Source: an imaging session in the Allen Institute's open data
# When the mouse stops working, more of its visual cortex fires

For 46 minutes a mouse ran on a disc and watched eight very familiar photographs, licking for water whenever the picture changed. It caught most changes, yet a patch in the upper layers of its primary visual cortex was almost silent. On an average flash, two of the 194 recorded excitatory neurons gave a detectable burst.

Then the mouse quit. It stopped running and let every later change pass, while the pictures kept coming. The cortex became busier. Cells that had been quiet began to fire in surges timed by the flashes, and the signal that had marked a changed picture shrank. The same neurons were therefore seen under the same stimuli in two very different states.

## The circuit and the experiment

The cells lie 175 micrometres deep, in layer 2/3. Excitatory neurons here receive visual input from layer 4 and the thalamus, excite one another, and project to higher visual areas. Local inhibitory neurons restrain them, and arousal and feedback from other areas adjust the balance.

The mouse was a female of nearly six months whose excitatory neurons made the calcium indicator GCaMP6f. One plane was imaged 31 times a second. A "transient" below means a clear calcium rise, typically one exceeding about 17% of resting fluorescence. It probably reflects a burst of spikes, so a "silent" cell may still fire single ones. The neuropil, the mesh of axons and dendrites between cell bodies, gives a second signal that pools many neurons. Its glow has been subtracted from the cells, and a steady 2.5 Hz ripple, presumably instrumental, from both.

Each picture appeared for a quarter of a second, followed by half a second of grey, and repeated until another replaced it. About 4% of flashes were omitted. The mouse had seen these pictures in 54 earlier sessions. Five minutes of grey screen came before and after the hour of pictures, and ten showings of a 30-second film ended the session.

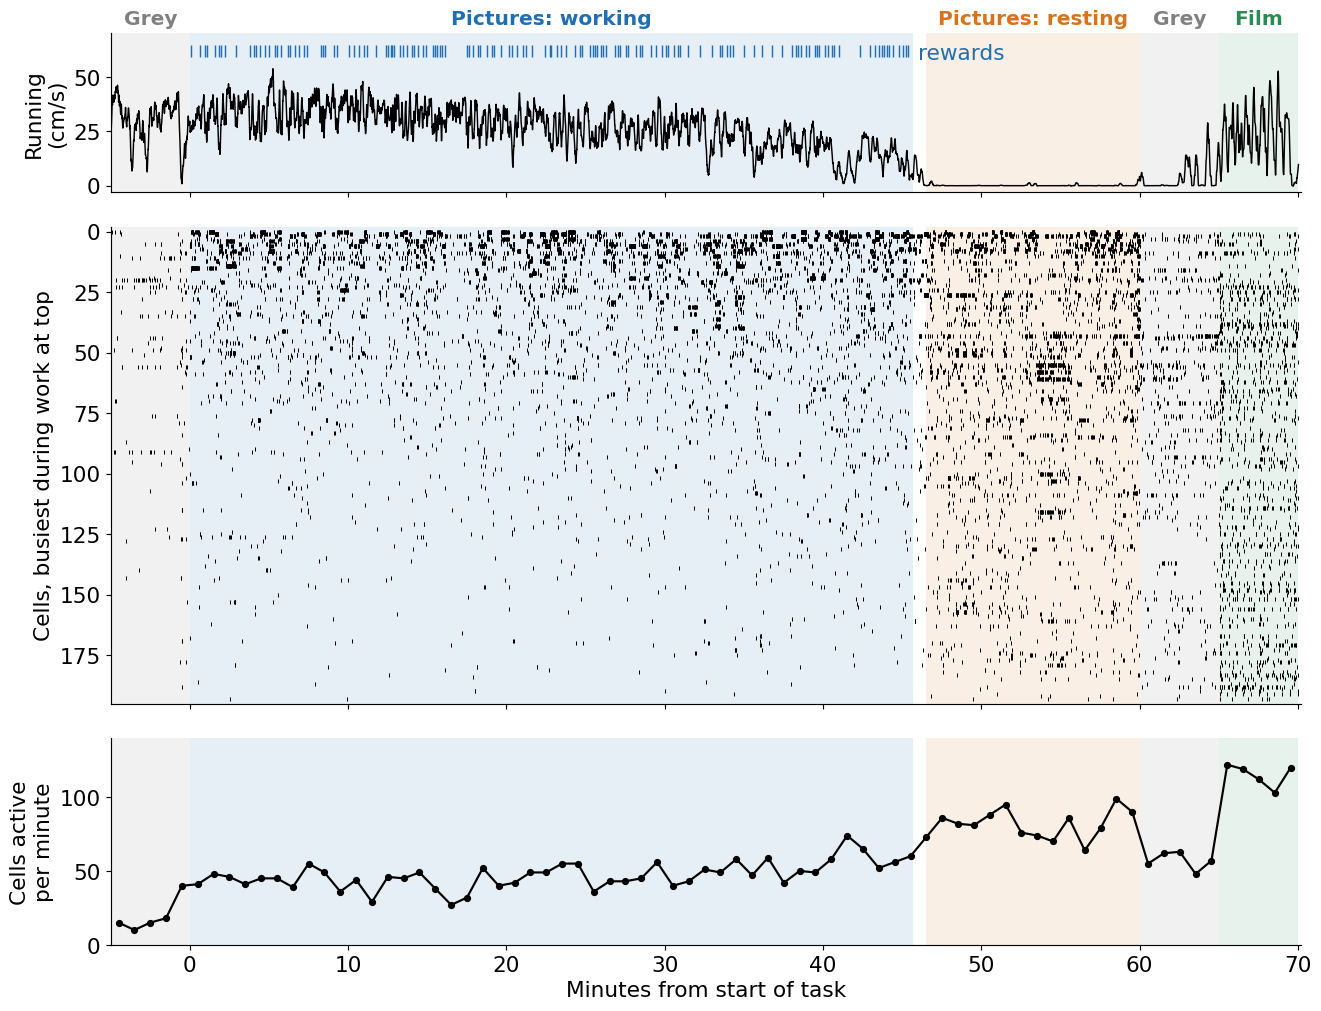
The figure shows the whole session, with one tick per transient. While working, the mouse ran at an average of 27 cm/s, caught 136 of 158 changes, and licked on 6 of 23 sham changes. It also cut short 63% of trials by licking early. After drinking almost a millilitre it missed all 71 remaining changes. Its pupil, which had widened throughout the task, returned to about its starting size. Its visible eye area shrank by more than a quarter and its gaze shifted sideways. I call these two periods work and rest. All measurements come from this one session, and the mechanisms offered are interpretations.

## A small code with two halves

### 1. Twenty cells identify the picture almost as well as all 194

During work the median cell produced 0.23 transients a minute, or one every four minutes. Ten cells produced 41% of all transients. On 23% of flashes, no cell produced one.

Averaging hundreds of flashes revealed a response to at least one picture in 89 cells (46%), whereas randomly shifted flash times revealed none. Of these cells, 54 responded to just one picture and 24 to two. Most responses were faint. The median responsive cell gave a transient on 4% of showings of its best picture. Only three cells did so on more than half, and the most dependable reached 93%.

The population's rise on a single flash identified the picture 73% of the time on held-out trials, against 12.5% by chance. The 20 busiest cells alone gave 70%, and the other 174 together gave 38%. Overall activity, which includes calcium lingering from the previous flash, gave 83%, 77% and 58%. The quiet majority thus holds a weaker copy of much the same information.

Other work on this task found that familiar pictures drive fewer excitatory cells, more selectively, than new ones (Garrett and colleagues, 2020). One possible cause is strong inhibition that lets only the best-matched cells reach bursting threshold. This session had no new pictures for comparison.

### 2. Two-fifths of responses come after the picture has gone

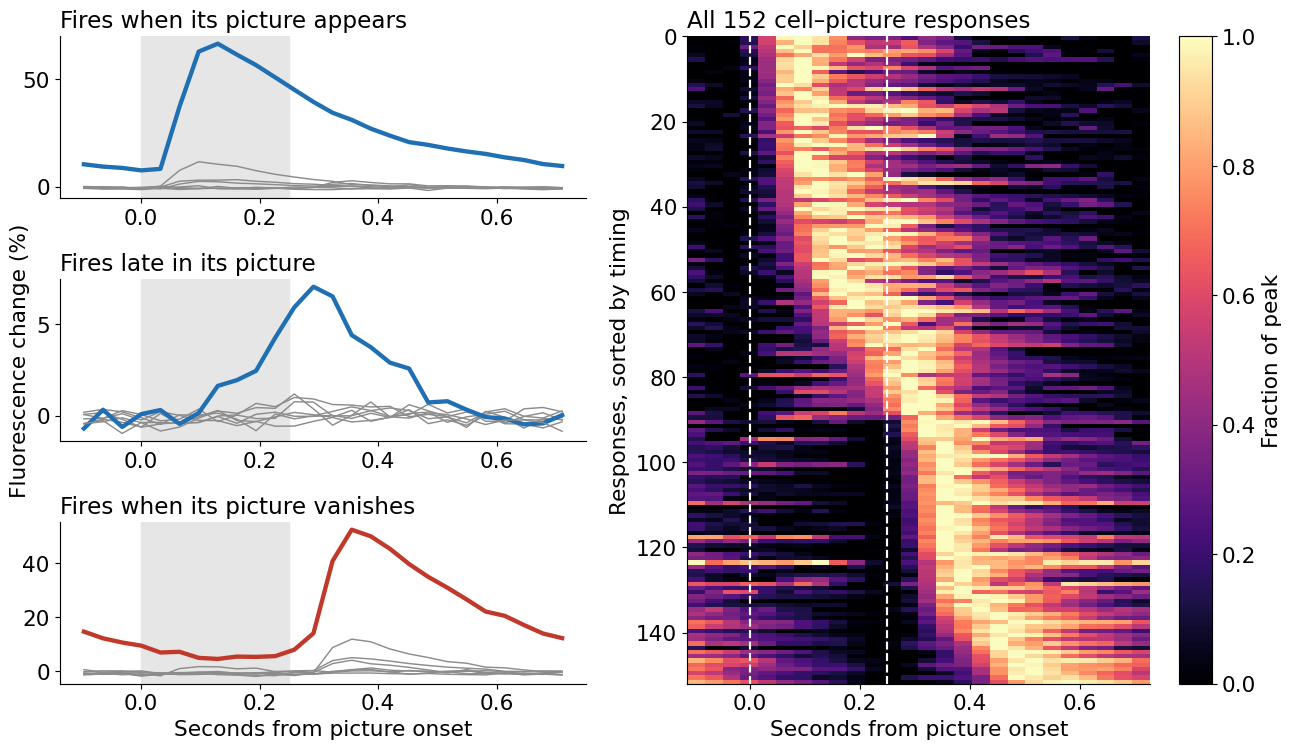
The left panels show three cells, each with its best picture in colour and the other seven in grey. Shading and dashed lines mark the flash.

Of 152 responses of a particular cell to a particular picture (right panel), 90 began during the picture. These onset responses reached half height at a median of 78 ms, although 19 took longer than 150 ms. The other 62, in 36 cells, began after the picture vanished, reaching half height a median of 64 ms later. Flash length never varied, so only this timing marks them as offset responses. Fifteen cells had both kinds, always for different pictures, though the tail of an onset response could hide a small offset response.

Offset responses were nearly as informative as onset responses. The rise in activity after the picture disappeared identified it 61% of the time, and the rise during the picture did so about 62% of the time.

Offset cells do not simply keep the beat of the flashes. When a flash was omitted they stayed quiet. No cell responded reliably to omissions, and activity during the gap identified the preceding picture only at about chance level (14%).

The likely mechanism is ordinary. A return to grey brightens every region that was dark and darkens every region that was bright, so it presents the picture's contrast in reverse. Release from inhibition may contribute. Either way, this layer signals each flash twice, through largely different neurons.

## What changes when the mouse quits

### 3. The quiet majority becomes more active

The number of cells firing in a given minute rose from 47 during work to 82 during rest. The average rate rose from 0.76 to 1.32 transients a minute, and more cells fired per flash for each of the eight pictures.

The increase was uneven. The 20 busiest cells hardly changed on average, going from 4.4 to 4.6 transients a minute, although three almost stopped. The other 174 went from 0.37 to 0.95. Established onset responses to repeated pictures fell by about 20%, largely through one strong cell, while offset responses held steady.

The extra firing still favoured particular pictures, but did not improve the code. A readout learned early in the session identified 70% of flashes late in work and 61% at rest. One relearned at rest did as well as one from an equal stretch of work, so the code seems to have shifted more than it degraded.

Slow drift may explain part of the rise. The tissue moved sideways by more than a cell's width during the hour, and cells that brightened tended to gain slightly more activity. Activity was also creeping up as the mouse's running slowed, reaching about 57 cells a minute in the last ten minutes of work. But quitting added a step of about 24 cells beyond the trend over time. Quiet cells whose brightness stayed constant still more than doubled their rate.

Running is known to increase visual responses in this area (Ayaz and colleagues, 2013), and the stronger onset responses during work agree. The surprise is that total activity went the other way, and stopping may be part of the reason. Late in work, quiet cells fired about 1.6 times as often when the mouse slowed or paused as when it ran, and rest raised this to 2.2 times. Running made little difference during the final grey period or the film. My guess is that running and engagement keep inhibition high during the flashes, holding weakly driven cells below threshold while sparing well-driven ones.

### 4. At rest, each flash ends in a surge and a silence

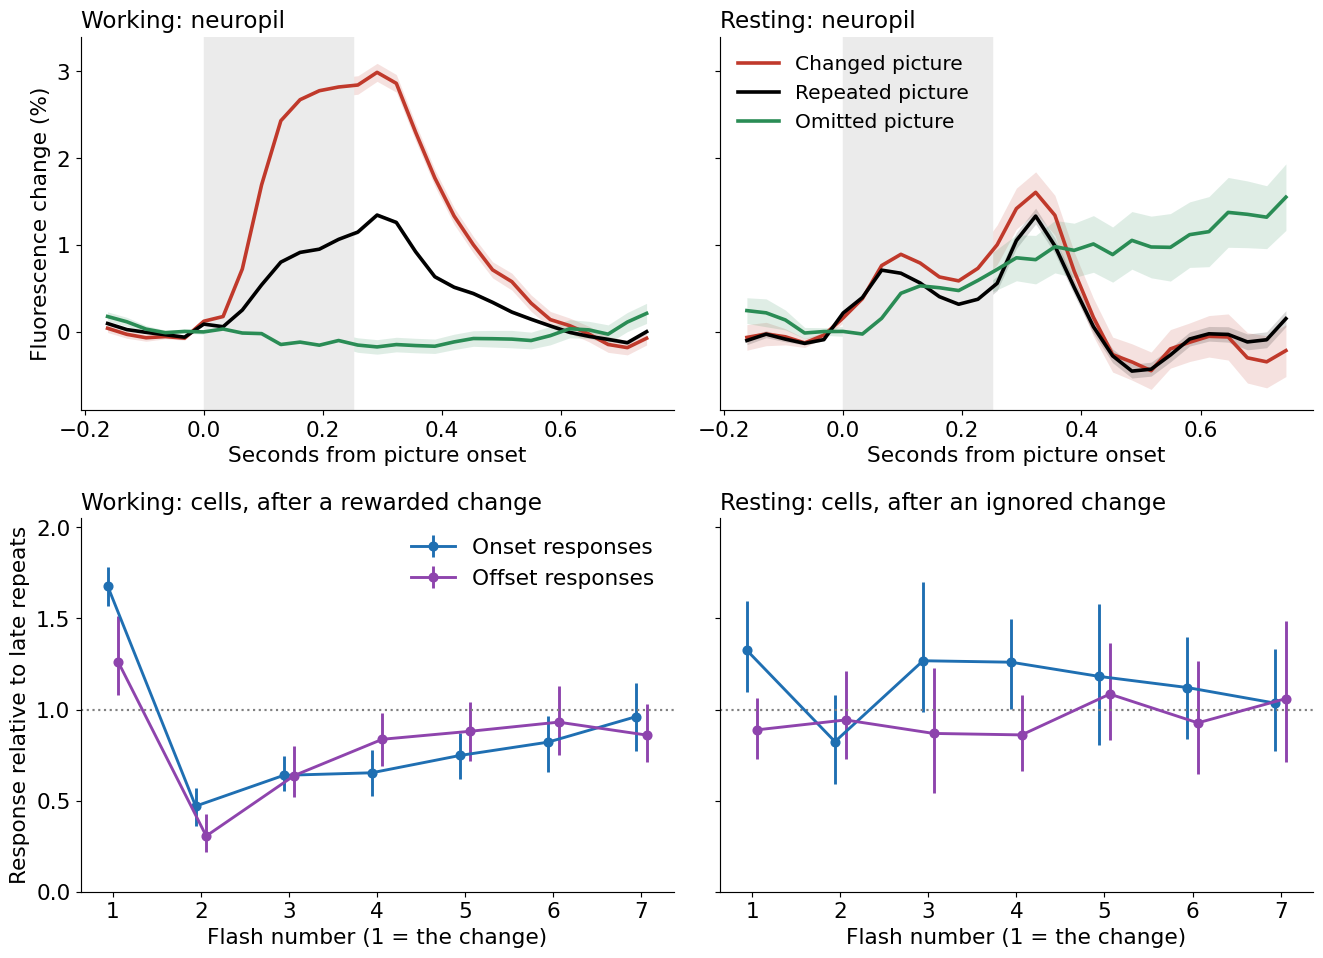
The upper panels show the neuropil, which also picks up a little screen light during the picture. During work, a repeated picture (black) produced one broad hump. At rest it produced two peaks, at roughly 0.07 and 0.32 seconds, then fell below baseline and recovered by 0.6 seconds.

The quiet cells followed a similar course. At rest their rate peaked at 2.5 transients a minute just after the picture vanished, four times the working value at that moment. About a tenth of a second later it collapsed to 0.14, a third of the working value. It then recovered to 0.8 while the screen stayed blank.

The average neuropil response looks rhythmic, and its 4 Hz component grew more than fivefold. But the flash timing itself favours 4 Hz, since onset and offset are a quarter of a second apart. Fluctuations not locked to the flashes had about 3.5 times more power near that frequency, yet they grew roughly threefold across the whole range from 0.5 to 5 Hz. The resting tissue swung more widely, with no clear rhythm of its own. Brain movement was smaller at rest and is an unlikely source. When the pictures ended and the mouse sat still before a grey screen, the swings fell back to about their working size.

Omissions differed too (green). During work the neuropil stayed flat through the gap. At rest it climbed by 1.1 ± 0.3% across 36 omissions. This suggests that each flash at rest is followed by suppression, from which the tissue escapes if the next flash fails to come.

Familiar stimuli are known to evoke oscillations near 5 Hz in mouse visual cortex (Gao and colleagues, 2021). Arousal is known to reduce the cortex's phasic responses to trains of stimuli (Shimaoka and colleagues, 2018). The surge and silence may be a quickly damped cycle of the same kind, in which excitation recruits inhibition. Calcium signals could hide a weak rhythm.

### 5. The change signal depends on state

During work, a changed picture evoked onset responses 1.65 times as large as a much-repeated one (95% interval 1.52 to 1.76). In the neuropil the factor was 2.6. Offset responses gained less, a factor of 1.2. One cell responded nearly four times as strongly to a change, while the most dependable cell showed no preference for changes to its best picture.

The neuropil distinguished a change from a repeat within 100 ms, well before the typical lick at 350 ms. Movement explains little of this. On 226 occasions the mouse braked and licked at an unchanged picture, and the neuropil gained only about a fifth of the extra signal seen on detected changes. The 22 changes missed during work gave an intermediate neuropil signal, but 18 of them involved just two of the pictures.

At rest, the neuropil's extra response to a change fell from 1.4% to 0.3% of baseline fluorescence. The advantage in onset responses fell, less certainly, to a factor of 1.33. Allowing for calcium left by the previous flash made it 1.1, indistinguishable from none, against 1.6 during work. This was no gradual fading. Late in work the neuropil factor was still 2.6.

A leading account of this task holds that synapses weaken with repetition, so that a different picture arrives through fresh synapses (Hu and colleagues, 2021). That could supply whatever advantage survives at rest. The larger advantage during work suggests that engagement amplifies the fresh input, through neuromodulation or feedback. The narrowed eye and the loss of running are rival explanations.

### 6. A reward is followed by a few seconds of weak vision signals

Simple adaptation predicts that responses decline from the first flash of a picture to a steady floor. The lower panels of the figure show something else. After a rewarded change, the second flash was the weakest of all. Onset responses fell to 47% of their level on late repeats, and offset responses to 31%. They then recovered over three to four seconds, even though the same picture kept repeating. The number of cells firing per flash went from 1.7 before the change to 2.9 on it, and then to 0.6.

The dip was much weaker, and not statistically clear, after ignored changes at rest, where the two kinds of response stayed at 82% and 94%. Onset responses did not dip after the few changes missed during work, or after unrewarded licks, when the mouse usually ran on. The eye stayed open and gaze barely moved.

The dip coincides with the mouse standing still and drinking. Unrewarded pauses also cut onset responses by a third but spared offset responses, so stopping probably explains only part of it. The remainder may reflect reward, drinking, or inhibition recruited by the large preceding response.

## What else drives the quiet cells

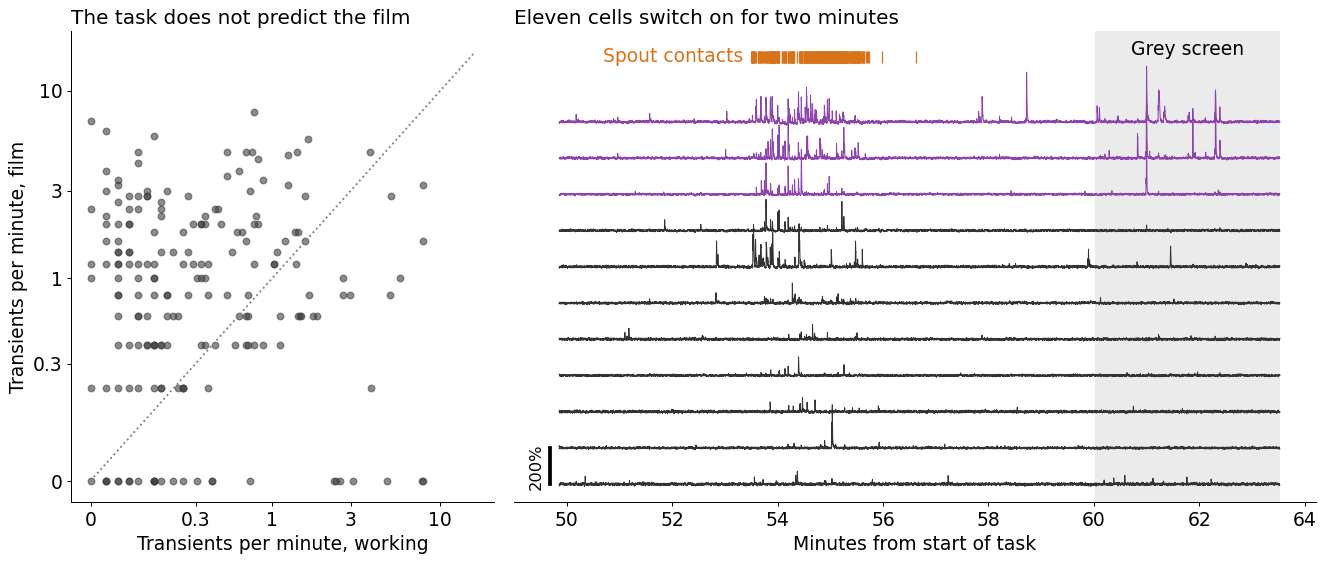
### 7. The film recruits a different set of cells

Many cells that ignored the pictures were able to see. The film evoked clear transients at repeatable moments in 72 cells, including nearly half of those with no detectable picture response. In 55 cells, its best moment raised fluorescence by more than 10% on held-out showings. Counting faint signals, some probably stray glow, 163 of the 194 cells followed the film. The mouse also ran in step with it, halting around each restart, but this explained few of the responses.

A cell's activity during work said nothing about its activity during the film, as the left panel shows. The rank correlation was 0.02, although the two halves of work agreed at 0.77 and the two halves of the film at 0.73. The 20 busiest task cells dropped to 1.0 transient a minute, below the 1.5 of the remaining cells. Drift is an unlikely cause, since rates during rest, only minutes earlier, predicted the film no better.

Much of the film's reach probably comes from its variety. With equal time and equal numbers of repeats, six seconds of film strongly drove about 15 cells, and the eight pictures drove 8 to 10. The busy cells of the task thus look less like a generally excitable class than like narrowly tuned neurons whose preferred features happen to be on the screen.

### 8. One scattered group switches on for two minutes, and part of it fires again without pictures

Midway through rest, the mouse touched the spout 336 times in 134 seconds, without reward. The contacts were slower and less regular than drinking, with a median spacing of 0.25 s against 0.13 s. It may have been grooming or pawing at the spout.

Eleven cells stood out during this episode (right panel). They averaged 10 transients a minute, against 0.26 during work, and supplied 41% of all transients in the episode. The same criterion found at most three such cells in any of 22 other equally long stretches. The eleven were spread across the field like any random set, and only one had a detectable picture response.

Ordinary drinking barely engaged them (0.4 transients a minute). Nor did the picture then on the screen when it appeared at other times during rest (1.4 a minute). They might receive input about a particular movement, or they might have seen the mouse's own paw or its eyelid, which fluttered. The contacts also held one picture on the screen for 180 flashes, so an effect of very long repetition remains possible.

About five minutes later, before a blank screen, three of these cells (purple) fired together again. Their correlations were 0.6 to 0.7, although they lay 8 to 20 cell widths apart. At least two of them fired together five times in five minutes, compared with twice in all 46 minutes of work. The other eight showed little such coordination. Shared input or mutual connections could bind the three, and a handful of events is no evidence of memory replay.

Such tight partnerships were exceptional. With the average picture response removed, the correlation between separated cells averaged about 0.01 during work and 0.02 at rest. Activity on the grey screen was low, at 0.18 transients a minute before the task and 0.63 afterwards. In the later grey period, the pattern of which pairs fluctuated together modestly resembled that during work (correlation 0.20). That resemblance grew when transients were left out, so much of it may be shared glow. The pattern barely resembled shared picture preferences (0.03), showing little trace of the eight pictures that the mouse had watched for 55 sessions.

## What this session suggests

In this patch of cortex, good performance went with a quiet background, a few dependable cells and a strong, early response to change. Disengagement left the picture code largely readable, but drew quiet cells into flash-timed surges and weakened the change signal. The mouse quit only once, and satiety, stillness, pupil size, eyelid opening and gaze all shifted together. The session cannot say which of those shifts is responsible.

